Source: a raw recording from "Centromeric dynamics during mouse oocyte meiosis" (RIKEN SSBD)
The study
A collection of confocal time-lapses of mouse oocytes in meiosis, on SUMO, PIAS ligases, Sgo2 and PP2A at centromeres and on centromeric cohesion.

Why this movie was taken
It is one of several recordings of oocytes expressing mNeonGreen-CENP-C, from Sgo2-/- and Sgo2+/+ genotypes; this oocyte is Sgo2-/-. Nobody chose it for what it shows, so it may be uneventful. Left panel: fluorescence, a maximum projection of 21 planes 1.2 µm apart, so depth is lost and objects at different heights can overlap. Green is mNeonGreen-CENP-C, which targets kinetochores; magenta is not named for this set and is probably H2B-mCherry (chromosomes). Right panel: transmitted light, middle plane only. The field is 30 µm wide. There are 398 frames, about 1.81 min apart, from 0 to 716.7 min; the meiotic stage at the first frame is not recorded. Jumps of the whole field are probably the microscope re-centring on the chromosomes. Images are smoothed, with gamma 0.8 and one fixed contrast per channel; bleaching is uncorrected. Seven frames are missing and are black.

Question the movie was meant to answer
The record states none; presumably, how do the chromosomes and their CENP-C-marked kinetochores behave over time in an oocyte lacking Sgo2?

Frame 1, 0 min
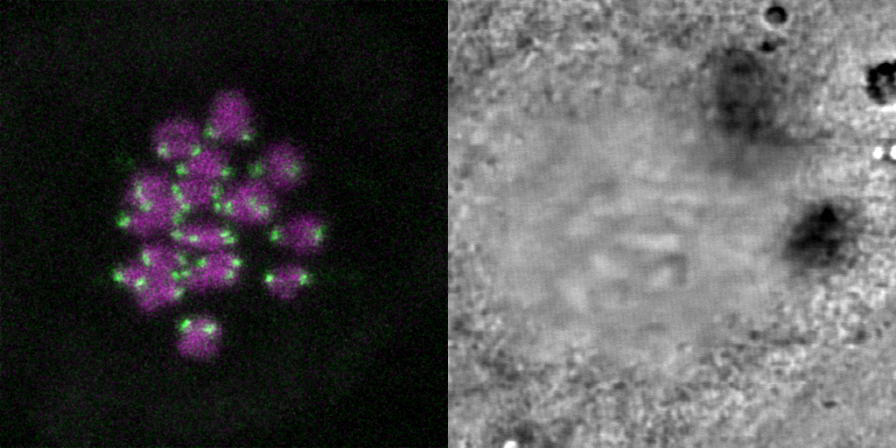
This is a mouse oocyte in meiosis I, and the units in view are probably bivalents: homologous chromosome pairs held by cohesin on the arms beyond crossovers. A mouse oocyte has 20, though overlap in the projection prevents a count. CENP-C marks the kinetochores, where spindle microtubules attach; the chromatin signal is probably H2B. Normally the two sister kinetochores of each homolog act together, so homologs are pulled to opposite poles. Separase then cleaves the arm cohesin at anaphase I, while Sgo2, with PP2A, keeps centromeric Rec8 dephosphorylated and uncut, holding sisters together until meiosis II. This oocyte lacks Sgo2. From other work, homologs should still separate, but sisters are expected to lose their connection early; Sgo2 has also been linked to correcting attachments and to checkpoint control.

The oocyte is probably in prometaphase I. Many bivalents carry CENP-C at two opposite ends, mostly along a shared axis, suggesting that a bipolar spindle is already pulling homologs apart. Yet chromosomes remain spread over about 14 by 18 µm, with a few outliers, so no tight plate has formed. The granule-poor cytoplasm around them fits a spindle region that excludes organelles. Some CENP-C signals look double, possibly resolved sister kinetochores or neighbouring bivalents overlapping.

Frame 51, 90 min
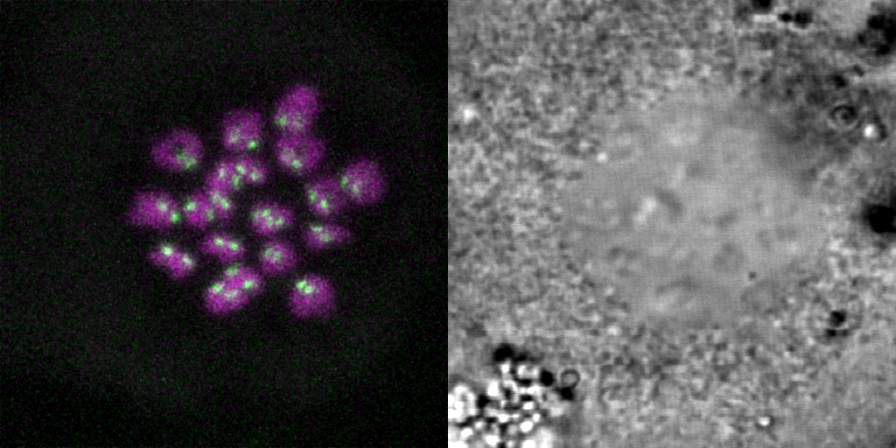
The homologs stay joined, and the spindle appears to swing round as it turns its bivalents. Their CENP-C pairs share an axis that rotates by roughly 30 to 45 degrees over the first 45 min. By 90 min many pairs are closer together in projection, about 1.5–2 µm where several spanned 2.5–3.5 µm, and the granule-poor region looks rounder. Both fit a spindle tilting toward the line of sight; a drop in tension across the bivalents could also shorten the pairs, and this view cannot exclude it.

The bivalents now lie as separate bodies in a disc. Around its edge, many have CENP-C on the inward side and chromatin bulging outward, already visible in outliers at the start. Kinetochores probably hold to the spindle while arms are pushed outward, as in the prometaphase belt described in mouse oocytes. Seen nearly end-on, even an aligned plate would look scattered, so alignment cannot be judged. No anaphase is visible, so loss of centromeric protection remains untested.

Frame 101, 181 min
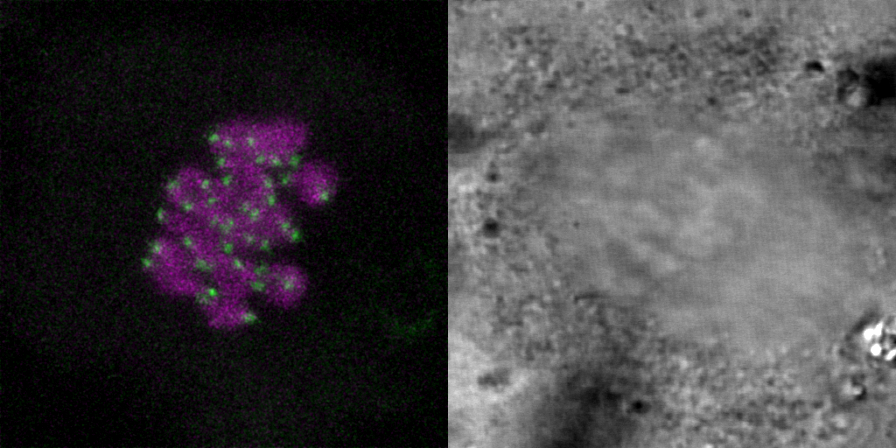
The spindle probably swings back toward the image plane, taking its still-joined homologs with it. Until about 150 min the bivalents keep their disc of separate bodies, with CENP-C pairs mostly 1–2 µm apart. By 166 min many lie parallel, stretched lengthwise with CENP-C at opposite ends, some about 3 µm apart. The granule-poor region has lengthened along much the same axis, as expected of a bipolar spindle seen from the side. This favours tilt as the main reason for the earlier shortening, though rising tension could also stretch the bivalents. The surrounding cytoplasm changes too, so the whole oocyte may have rolled.

By 181 min the chromosomes form a more compact mass in projection. This could be congression, but a disc seen more edge-on would also overlap this way. Two bodies stay apart on one side, possibly unaligned bivalents. CENP-C appears as many scattered spots that cannot be paired reliably, so sister splitting cannot be judged. The chromatin has not divided into two sets, so anaphase I is not evident.

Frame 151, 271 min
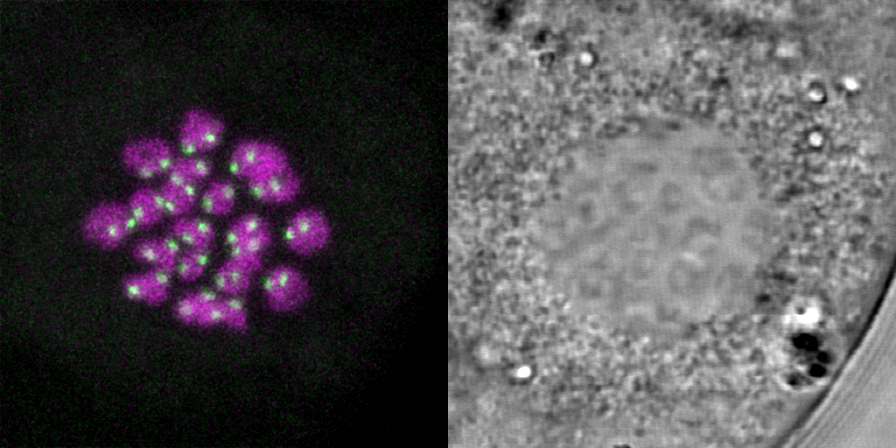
The bivalents stay joined and keep their disc while the spindle probably swings through the line of sight. CENP-C pairs that spanned about 3 µm at 211 min close to roughly 1 µm by 240–256 min, as the compact mass opens into a disc about 15 µm across and the granule-poor region becomes round. By 271 min many pairs lengthen again, to 1.5–2 µm, along a different axis, as expected if the spindle tips past end-on. Such a reversible change fits tilt better than lost tension. The 181 min compaction therefore need not be congression, and the two bodies then thought unaligned are probably belt bivalents.

The belt is clear near end-on: an outer ring with CENP-C facing inward and arms outward surrounds smaller bodies. About 19 bodies can be told apart at 256 min, some touching, and the whole group carries little more than 40 CENP-C spots. Twenty intact bivalents whose sister kinetochores stay together would give 40, so there is no sign of wholesale separation of homologs or sisters. The cortex, glimpsed at about 150 min and lost by 181 min, returns about 15 µm away, through spindle migration, oocyte rolling or re-centring.

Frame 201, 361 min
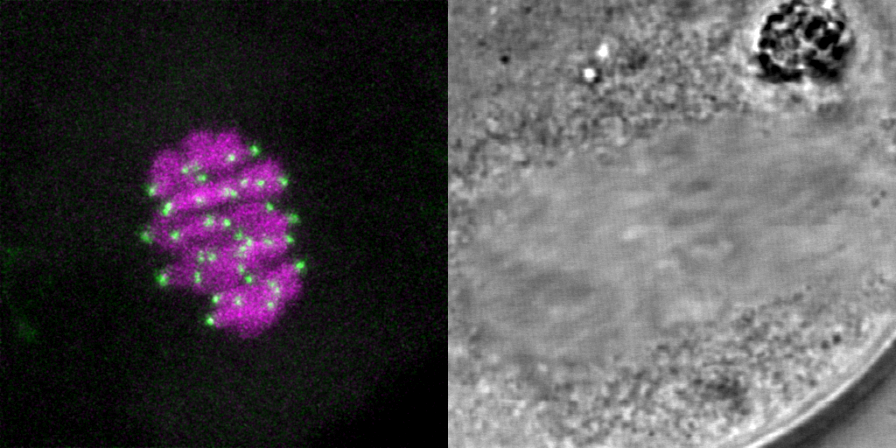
The spindle probably completes its swing into the image plane, presenting its still-joined bivalents side-on. CENP-C pairs, 1–2 µm apart at 271 min, span roughly 3 µm by 316 min as the bivalents line up in parallel, while the round granule-poor region lengthens to nearly the width of the field. Spindle growth and bivalent stretching may add to the tilt, and rolling of the whole oocyte could contribute.

From 330 to 361 min the outlying bivalents merge into a more compact mass, with CENP-C at the poleward faces on both sides. Side-on viewing makes alignment easier to judge: the chromosomes are centred along the visible spindle, yet the group remains about 9–10 µm deep along the axis, with many kinetochores inside it. Bivalents are probably staggered rather than held in a thin plate. Final stretching just before anaphase is possible, but no gap divides the chromatin, so homolog separation is not established. Sister cohesion remains untested.

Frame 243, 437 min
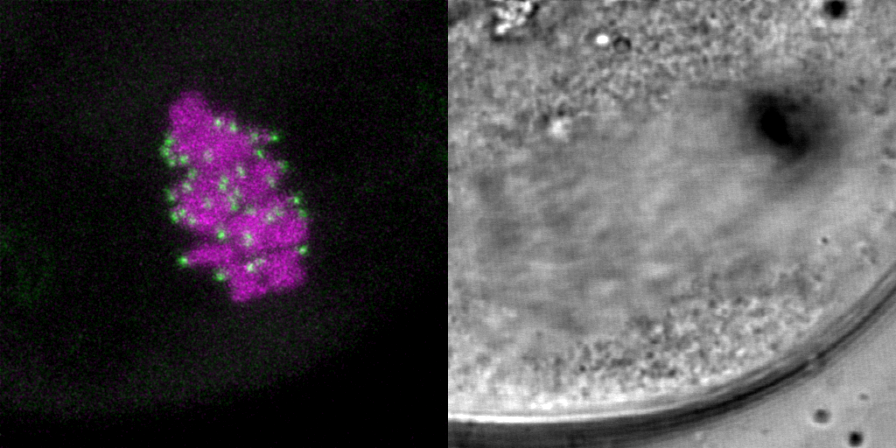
Individual bivalents are moving back and forth along the spindle while the spindle stays nearly side-on, so these shifts owe less to tilt than earlier ones. Two bivalents protrude toward one pole at 374 min, another lies toward the opposite pole by 386 min, and others are out of register through 424 min. Several displaced bodies carry CENP-C at both ends, about 3–4 µm apart, so they are probably intact bivalents under tension. The gaps and internal rows of CENP-C then reflect staggered bivalents, not homologs parting.

Changing pull from the two poles, or attachments being released and remade, could drive this. In other work, Sgo2 loss impairs MCAK recruitment to kinetochores and increases bivalent stretching, which might contribute, but normal bivalents also oscillate and no control is shown here.

By 437 min the outliers have rejoined a slightly thinner, slanted plate about 7–9 µm deep. Alignment has improved modestly, perhaps temporarily. Anaphase I has not begun, so centromeric cohesion remains untested.

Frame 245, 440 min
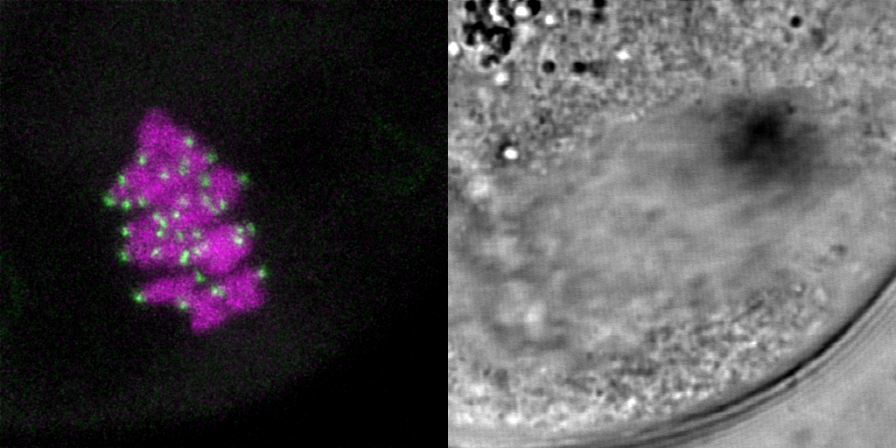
The bivalents loosen from one another side by side, returning to the grouping they had a few minutes before, and anaphase I is not established. The clefts visible at 430–435 min had mostly closed at 437 min and are open again by 440 min, leaving roughly three groups with clefts running along the spindle axis. Homologs leaving for opposite poles would instead open a gap across the spindle midzone, and chromatin still spans it there. In the slender body near the cortical edge, the nearest candidate CENP-C pair stays about 2.5–3 µm apart, so no lasting stretch of that bivalent is shown; a third spot further along leaves the pairing uncertain. CENP-C on the two outer faces of the group farthest from that edge lies about 1 µm farther apart. Stronger poleward pull, or early loosening of arm cohesion, could explain that, but oscillation and overlap could as well.

The chromosomes and some nearby cytoplasm shift about 3.5 µm in under 4 min, while the cortex shifts about 2 µm. Streaming or oocyte rolling, on top of re-centring, fits better than independent chromosome travel. The modest alignment gained at 437 min has loosened slightly. Sister cohesion remains untested.

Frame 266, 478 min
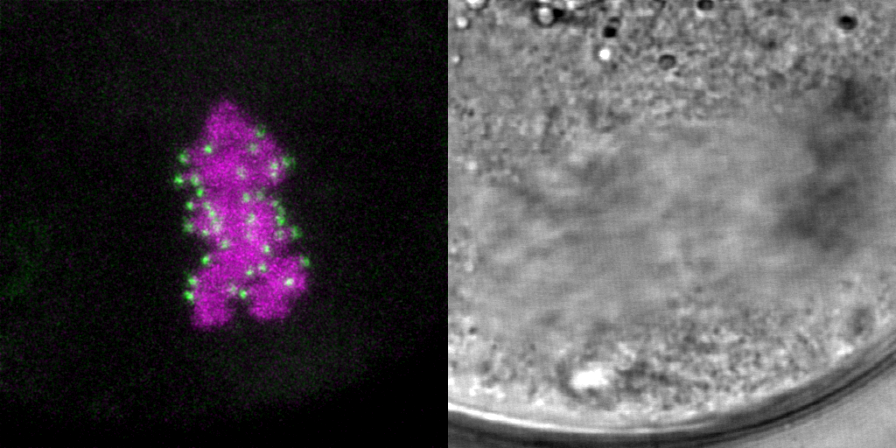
The bivalents draw back together, so the loosening at 440 min was temporary and not the start of anaphase I. The clefts change place as the bivalents keep shifting: one near the cortical edge is displaced toward one pole at 453–459 min, and others are staggered at 466 min. By 478 min most gaps have closed and the plate is roughly 1 µm thinner, about 7–8 µm deep, with CENP-C more clearly along both poleward faces. Continuing attachment adjustments and more balanced pull could explain this, though a small spindle rotation may contribute.

The stretched group nearest the cortex resolves by 453 min into two side-by-side bodies, each with CENP-C at opposite ends, about 3–3.5 µm apart, and a similar arrangement persists. They are probably two intact bivalents, which weakens the earlier suggestion of loosened arm cohesion. Internal CENP-C remains, so alignment is incomplete. Homologs have not separated, presumably because separase is still restrained, and sister cohesion remains untested.

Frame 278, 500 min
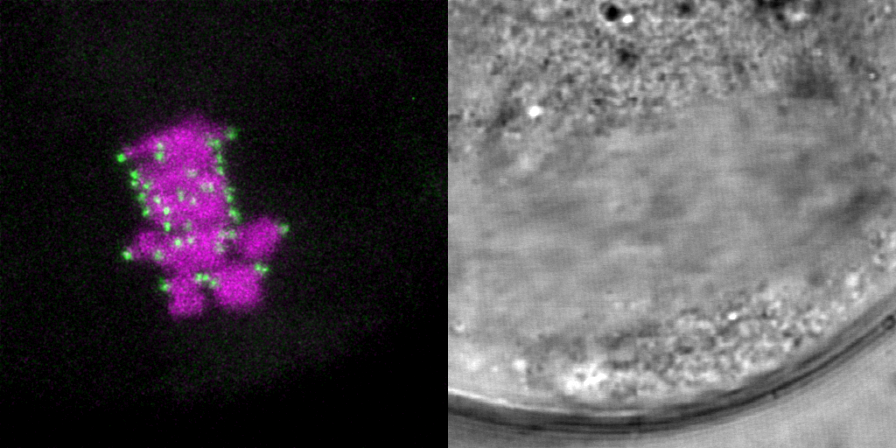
The two spindle poles are pulling hard on still-joined bivalents, and alignment becomes uneven. Between 482 and 486 min two kinetochores lead tapered chromatin about 2 µm or more toward one pole. The tongue farther from the cortex, tipped by CENP-C, persists to 500 min. Mouse centromeres lie near chromosome ends, so a strong pull would draw that end out first. Its partner kinetochores cannot be identified with confidence, so a displaced bivalent and a more stretched one remain alternatives.

From 496 to 500 min the bivalents farther from the cortex form a neater block, with CENP-C rows on both poleward faces about 5–6 µm apart. Nearer the cortex, one body moves toward the opposite pole. It has CENP-C at both ends, about 3.5 µm apart, so it is probably an intact, off-plate bivalent rather than a departing homolog.

Close CENP-C doublets might be sister kinetochores, but neighbouring bivalents could overlap there. No gap crosses the midzone, so anaphase I is not evident and sister cohesion remains untested.

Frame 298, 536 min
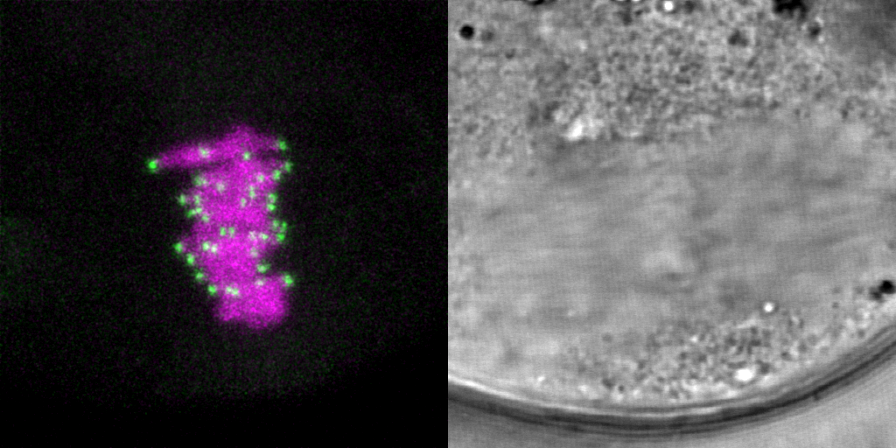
The bivalents farther from the poleward tongue regain alignment, while the tongue itself keeps being pulled out and partly let back, so attachments are still being adjusted. The off-plate bivalent nearer the cortex is drawn back within about 13 min and its gap closes, leaving CENP-C along both poleward faces, about 6–7 µm apart. Some kinetochores lag behind these rows, and the cleft in the body nearest the cortex opens and closes.

The tongue's leading kinetochore stands about 2 µm ahead of its neighbours at 505–513 min, nearly rejoins them at 518 min, then advances again by 524 min and stays out. A second CENP-C spot follows 3–4 µm behind it along the chromatin, much like other bivalents. That spot may be its partner, which would favour a displaced, intact bivalent over an unusually stretched one, though overlap leaves this uncertain.

The plate slants more by 531 min and partly recovers, perhaps as the spindle turns. Chromatin still bridges the midzone, so anaphase I has not visibly begun and sister cohesion remains untested.

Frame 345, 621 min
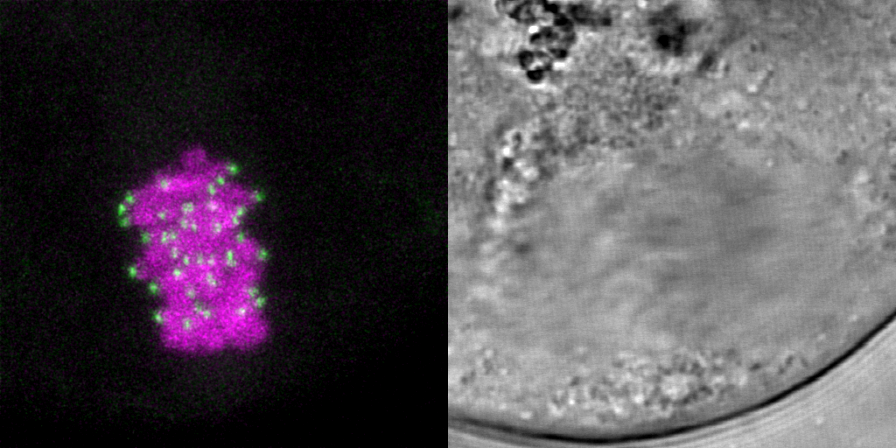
The spindle holds most bivalents level for another half hour, then loses that alignment. From about 543 to 558 min the chromatin is at its thinnest along the spindle since the side-on view began, about 7 µm deep, with CENP-C in an even row on one poleward face. By 578 min the plate has split into about four tiers separated by slanted clefts and is about 8.5 µm deep. The outermost CENP-C signals, counting the tongue, lie 9–10 µm apart throughout, so bivalents have slipped out of register more than the group has lengthened. The clefts largely close by 607 min, but at 621 min the plate is still thick, with many kinetochores inside it.

The poleward tongue is drawn back by 578 min. A similar one is out at 603–610 min and gone by 621 min. Midway along the plate, another body tipped by CENP-C stands out toward the same pole from about 606 to 617 min and is level again by 621 min. Both suggest reversible pulling rather than homologs leaving.

Chromatin still spans the midzone more than ten hours into the recording. Anaphase I may be late: in other work, about 40% of oocytes lacking Sgo2 failed to activate the anaphase-promoting complex, because Sgo2 helps silence the spindle checkpoint (PMC3816256). Unresolved attachments or persistent checkpoint signalling could explain the delay here, as could imaging stress. Sister cohesion remains untested.

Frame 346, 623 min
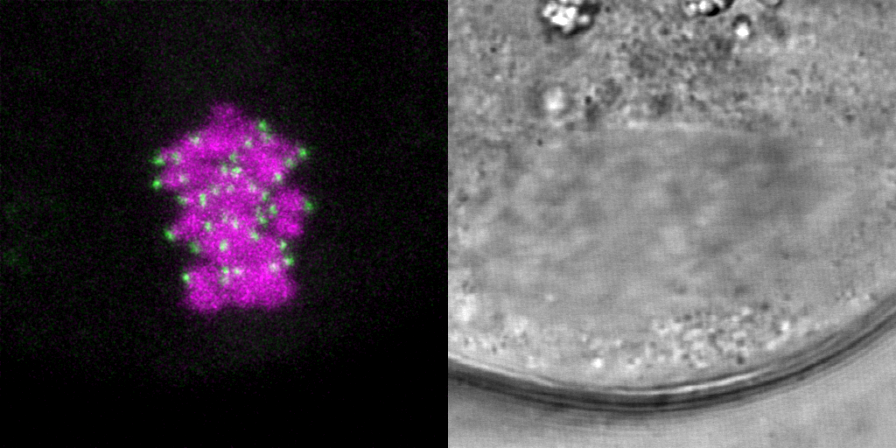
The bivalents are being pulled further out of register, but they remain joined and anaphase I is not evident. In under 2 min one body about midway along the plate moves roughly 1 µm further toward one pole than its neighbours, and a cleft opens behind it. CENP-C marks its outer tip and probably its inner side, about 2–2.5 µm apart, as expected of an intact, displaced bivalent rather than a departing homolog, though overlap could produce the same pairing. The outermost kinetochores on the two faces also lie about 0.5 µm farther apart, and the body nearest the cortex becomes notched. Changing poleward pull probably drives these shifts, with a small rotation contributing.

Chromosomes and cortex move together by about 3 µm, so most of that motion is re-centring, and the granule-poor region shows no sign of the spindle tipping. Chromatin still spans the midzone, so sister cohesion remains untested.

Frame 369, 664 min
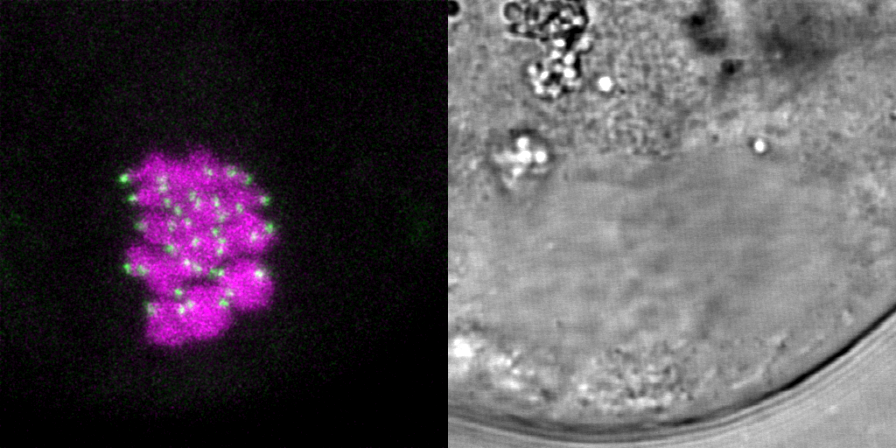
The poles keep rearranging joined bivalents, with no lasting separation of homologs. The body displaced at 623 min stands out further at 630 min and is back among its neighbours by 637 min, which supports an intact bivalent under changing pull. From 643 min CENP-C lines both poleward faces more evenly. The outermost signals still lie about 10–11 µm apart with many kinetochores between them, so bivalents probably remain staggered along the axis.

The edge nearest the cortex stays unsettled. By 653–657 min a gap of about 1 µm across the spindle axis divides two bodies there, resembling a local homolog split. Each retains CENP-C toward the plate interior with chromatin bulging outward, as in belt bivalents, and the gap closes by 664 min, so neighbouring bivalents moving apart fits better than anaphase.

One CENP-C doublet near a poleward face recurs from 630 to 664 min, its spots about 1 µm apart. Separated sister kinetochores or overlapping neighbours could produce it, so sister cohesion remains unresolved. The chromosomes have not clearly moved closer to the cortex.

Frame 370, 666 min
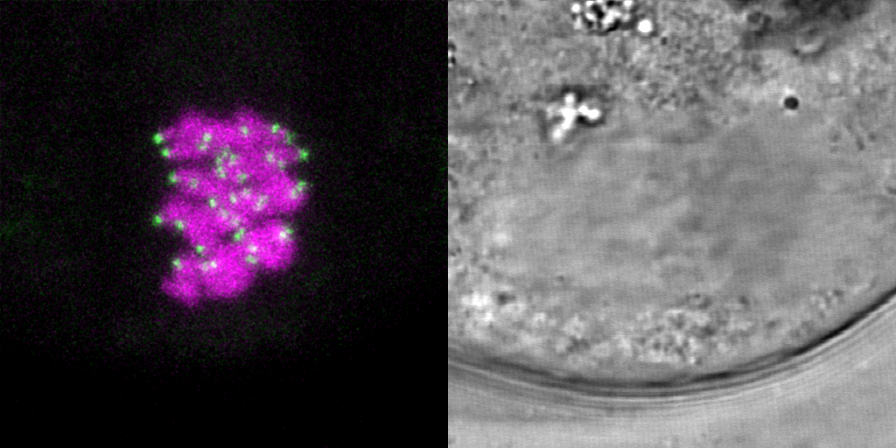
The bivalents loosen from one another side by side while the pull along the spindle stays about the same. Clefts deepen between the chromatin tiers on one poleward side, and the two bodies nearest the cortex become more distinct. The outermost CENP-C signals on the two faces remain about 10 µm apart, and chromatin still bridges the midzone. This resembles earlier reversible staggering rather than anaphase I. Kinetochores inside the plate also regroup, with several drawing into a cluster. Small attachment adjustments could do this in under 2 min, but slight spindle rotation would also change the overlap.

One CENP-C doublet at the cleft side of the plate widens from about 1 to 1.5 µm along the spindle axis. Two neighbouring bivalents sliding past each other could explain it as well as separated sister kinetochores, so sister cohesion remains unresolved.

Chromosomes, cytoplasm and cortex shift together by about 3.5 µm, so this is mostly re-centring and not spindle migration.

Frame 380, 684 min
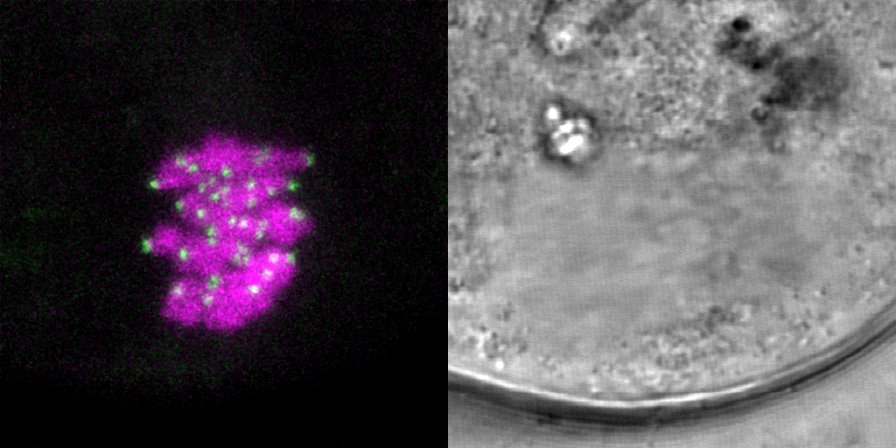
The poles are pulling separate bivalents out of line in opposite directions, with no coordinated separation of homologs. Midway along the plate, one body advances toward one pole between about 672 and 679 min and then holds, its tip about 2 µm beyond the adjoining tier. The CENP-C spot at its tip and the next one inward part from about 1.5 to 2.5 µm. They could mark the two ends of an intact bivalent turning or stretching along the spindle, though the inner spot may belong to a neighbour. Farthest from the cortex, tapered chromatin tipped by CENP-C extends toward the opposite pole from about 675 min. These tongues lie in different tiers, so they are unlikely to be two halves of one dividing bivalent.

Nearest the cortex, the separate bodies merge in projection by 679–681 min, another temporary gap. Chromatin still bridges the midzone and the faces remain roughly 10 µm apart, so force is being redistributed without anaphase I. Kinetochores remain scattered inside the plate, and sister cohesion stays untested.

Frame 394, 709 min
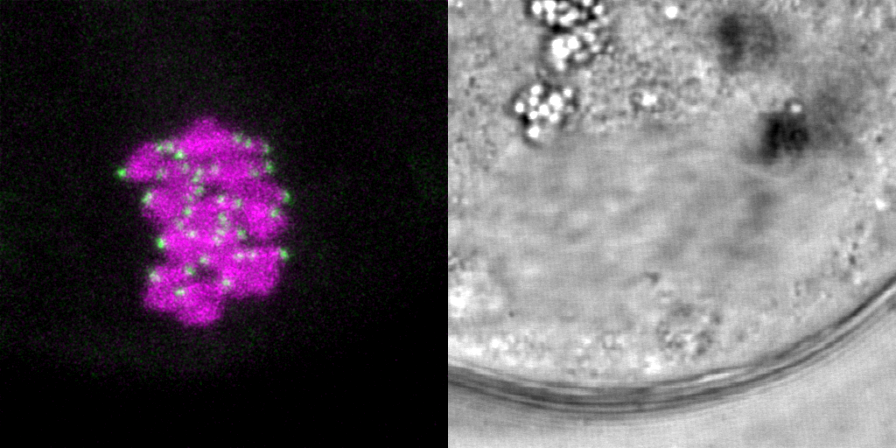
The poles are letting some bivalents back into line while pulling others out, so force keeps being redistributed about 25 min later without anaphase I. The body midway along the plate holds its poleward position until about 697 min, then draws back level with its neighbours by 709 min. This favours a displaced, intact bivalent over a departing homolog. Farthest from the cortex, the tapered chromatin reaching the opposite pole shortens from 693 min, while another CENP-C-tipped tongue in that tier still leads toward the first pole, about 2 µm ahead of the next tier.

Nearest the cortex, the merged bodies part again from 693 min around a small gap. By 706 min one lies lengthwise along the spindle, with three CENP-C spots in a row. Neighbouring bivalents sliding or turning could align them, so they do not demonstrate split sisters.

The outermost kinetochores close to about 10 µm apart at 693 min and are back to about 11 µm by 709 min, so the group shortens and lengthens without dividing. Chromatin bridges the midzone, and the chromosomes have not clearly approached the cortex. Sister cohesion remains untested.

